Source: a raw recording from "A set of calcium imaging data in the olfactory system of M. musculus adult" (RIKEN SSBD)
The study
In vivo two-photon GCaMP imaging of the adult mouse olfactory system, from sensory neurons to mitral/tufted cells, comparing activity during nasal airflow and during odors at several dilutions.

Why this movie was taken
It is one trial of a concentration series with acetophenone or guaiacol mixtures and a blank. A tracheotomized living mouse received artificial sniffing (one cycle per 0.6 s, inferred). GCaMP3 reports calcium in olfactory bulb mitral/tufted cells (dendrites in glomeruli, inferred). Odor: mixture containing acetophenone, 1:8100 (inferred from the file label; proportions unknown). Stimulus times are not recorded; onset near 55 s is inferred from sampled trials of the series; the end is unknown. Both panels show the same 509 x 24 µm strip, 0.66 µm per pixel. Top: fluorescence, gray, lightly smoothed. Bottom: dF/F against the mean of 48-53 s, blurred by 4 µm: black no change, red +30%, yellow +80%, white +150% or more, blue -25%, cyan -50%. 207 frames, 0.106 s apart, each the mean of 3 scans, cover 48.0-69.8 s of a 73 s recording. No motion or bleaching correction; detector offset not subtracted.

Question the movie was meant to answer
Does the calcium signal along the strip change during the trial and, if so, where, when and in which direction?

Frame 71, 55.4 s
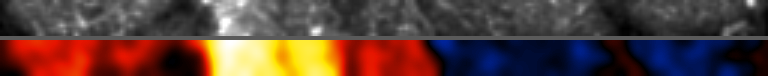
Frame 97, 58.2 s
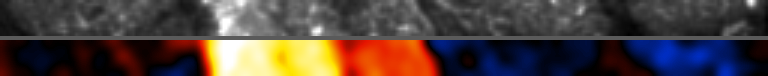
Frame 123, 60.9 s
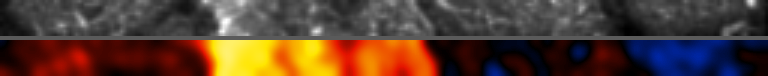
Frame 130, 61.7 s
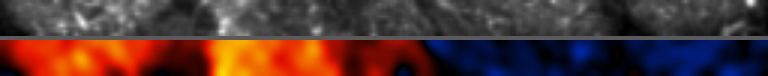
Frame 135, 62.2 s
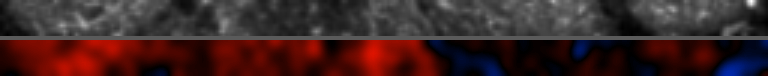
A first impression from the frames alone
Far neuropil loses level and airflow rhythm during odor, then overshoots on release. Seen: calcium sits 10-13% below baseline with its airflow swing nearly gone, then climbs to about 17% above baseline at 61.9-62.0 s, above its pre-odor crests, and regains rhythm. Notes: absent in the blank. Inference: loss of rhythm as well as level points to gated input (suppressed sensory firing or presynaptic inhibition) rather than subtractive dimming, and the overshoot suggests rebound. The overshoot falls near the airflow crest the main stretch skips, so it may be one enlarged airflow response.

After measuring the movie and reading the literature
Odor silences one glomerulus, then one big pulse
In one spot of the mouse smell centre, in one trial, a faint acetophenone-containing odor nearly silenced the calcium pulses that normally follow each puff of air through the nose, and just after the odor ended there was one unusually large pulse before normal-sized pulses returned.

What counts against the stronger claims comes first. The full sequence occurs in 1 of 5 trials. No repeat trial, static label, z-stack, sensory-axon recording or drug test was available. Across concentrations the overshoot does not follow the dip.

In this tracheotomized mouse, air drawn through the nose drives a calcium pulse every 0.6 s in mitral/tufted dendrites. In the region beyond the dark gap that pulse falls from 0.110 to 0.033 peak to trough during odor, in 8 of 8 cycles, with mean crest below the lowest pre-odor trough. No pre-odor or blank window overlaps. The area at x 440-620 keeps its pulses, so airflow did not stop. Local shift stays within 0.1 px to 65.6 s and a nearby bright spot is steady.

On release the signal exceeds all earlier values at 61.86 s. One upstroke is enlarged, 0.277 against at most 0.149 before; the following ones are normal or smaller, riding on a falling level. The first reader's caveat about a single enlarged airflow response was therefore largely right, and my own first draft overstated it.

The enlarged first pulse recurs in 2 of 3 other odor trials, at 1:900 and 1:300, without a net dip, and is absent from the guaiacol trial and the blank. Guaiacol excites this region and leaves it silent afterwards.

Processing is an unlikely source. Three-scan averaging still leaves five to six samples per cycle; the 4 µm blur is small beside the region; offset left in scales amounts without making a rhythm vanish. The excerpt ends at 69.8 s, so later drift cannot be judged. Uncorrected focus change and scattered light from bright neighbours (gap +0.22 to +0.29 at higher concentrations) remain limits.

The best reading is odor-specific suppression of one glomerular unit's airflow-driven activity; this is inference. Loss of rhythm does not prove gated input. Excited neighbours in the strip are not sufficient inhibitors, since in 2 of 2 post-odor periods they stay high while this region pulses normally. The overshoot may be rebound or weak excitation by clearing odor; PMC6597857 reports the latter kind of transient.

Suppression during odor followed by rebound in mitral/tufted glomeruli is reported in PMC13066794. What remains is a cycle-resolved single example: rhythm erased, one large pulse, rhythm back. The probable source paper could not be read and may show it.

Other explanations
1. Focus or lateral motion: against, shift 0.1 px or less to 65.6 s, steady bright spot, confined footprint. About 4%; z motion not directly measured.
2. Airflow failure or valve artefact: against, x 440-620 keeps 0.81-1.11 of its swing; blank has valve-like transients at about 55.4 and 61.3 s in the left region but no far dip or overshoot. About 3%.
3. Spontaneous fluctuation: against, no pre-odor or blank window comes near. About 2%, with n = 1 trial of the condition.
4. Overshoot is weak odor excitation during clearance, not rebound: about 40%. For: grows with concentration (0.19, 0.25, 0.36), appears without a net dip at 1:900 and 1:300 (dip integrals -0.67, +0.01, +0.47), Acp300 excites the region early in odor, mainly one pulse. Against: at 1:8100 the first odor cycle shows no excitation.
5. Inhibition from excited neighbours in the strip: timing fits (half-fall 61.54-61.75 s, far overshoot 61.86 s). Against sufficiency: after odor in 2 of 2 trials (Acp900, Acp300) the first neighbour sits at about +0.5 to +1.0 while far has normal swing and level. Unseen glomeruli remain possible.
6. Scattered light hides a dip at 1:900 and 1:300: plausible, dark gap +0.22 and +0.29 against +0.04 here; it cannot be corrected from these files.

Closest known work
NEAREST: PMC13066794 (opened, passages read). Same: two-photon imaging of mitral/tufted dendrites in mouse glomeruli (Thy1-GCaMP6f), 5 s odors including acetophenone; OFF-responding glomeruli suppressed during odor, and 'rebound excitation of glomeruli after suppression'. Differs: passive odor presentation; in the passages read no cycle-by-cycle airflow rhythm. Left as new: only the cycle-resolved form, from one trial.
PMC6597857 (opened, passages read): artificial inhalation; suppressed mitral/tufted cells, clean-air responses, post-odor transients attributed to incomplete odor clearance (supports rival 4). Differs: mainly cell bodies, 0.25 Hz.
PMC11908152 (opened, passages read): suppressed glomeruli and suppression-to-excitation with concentration. No airflow rhythm or rebound in the passages read.
PMC7378796, PMC13116878 (opened, passages read): respiration locking and airflow-driven basal activity; not odor suppression of it with rebound.
PMC7335155 (opened, passages read): sensory-neuron antagonism; mechanism only.
PMC3610170 (opened, passages read): offset responses from sniff bursts in awake mice; artificial sniffing here makes that unlikely.
Inagaki 2020, Economo 2016, Iwata 2017: not opened, known through citations.

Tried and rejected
My first draft's 'several enlarged crests': rejected, only the first upstroke is clearly enlarged. Gray-panel amounts (-20%, +35%) rejected because gamma and display contrast inflate them. Dip predicting overshoot across trials rejected. In-strip neighbours as sufficient inhibitors rejected. Dip-swing correlation does not hold for Gua8100's post-odor silence (r -0.03), so 'same silent floor' rests on level and amplitude only. Colour-panel amounts are likely underestimates: detector offset is not subtracted. Two last searches were refused at the limit.

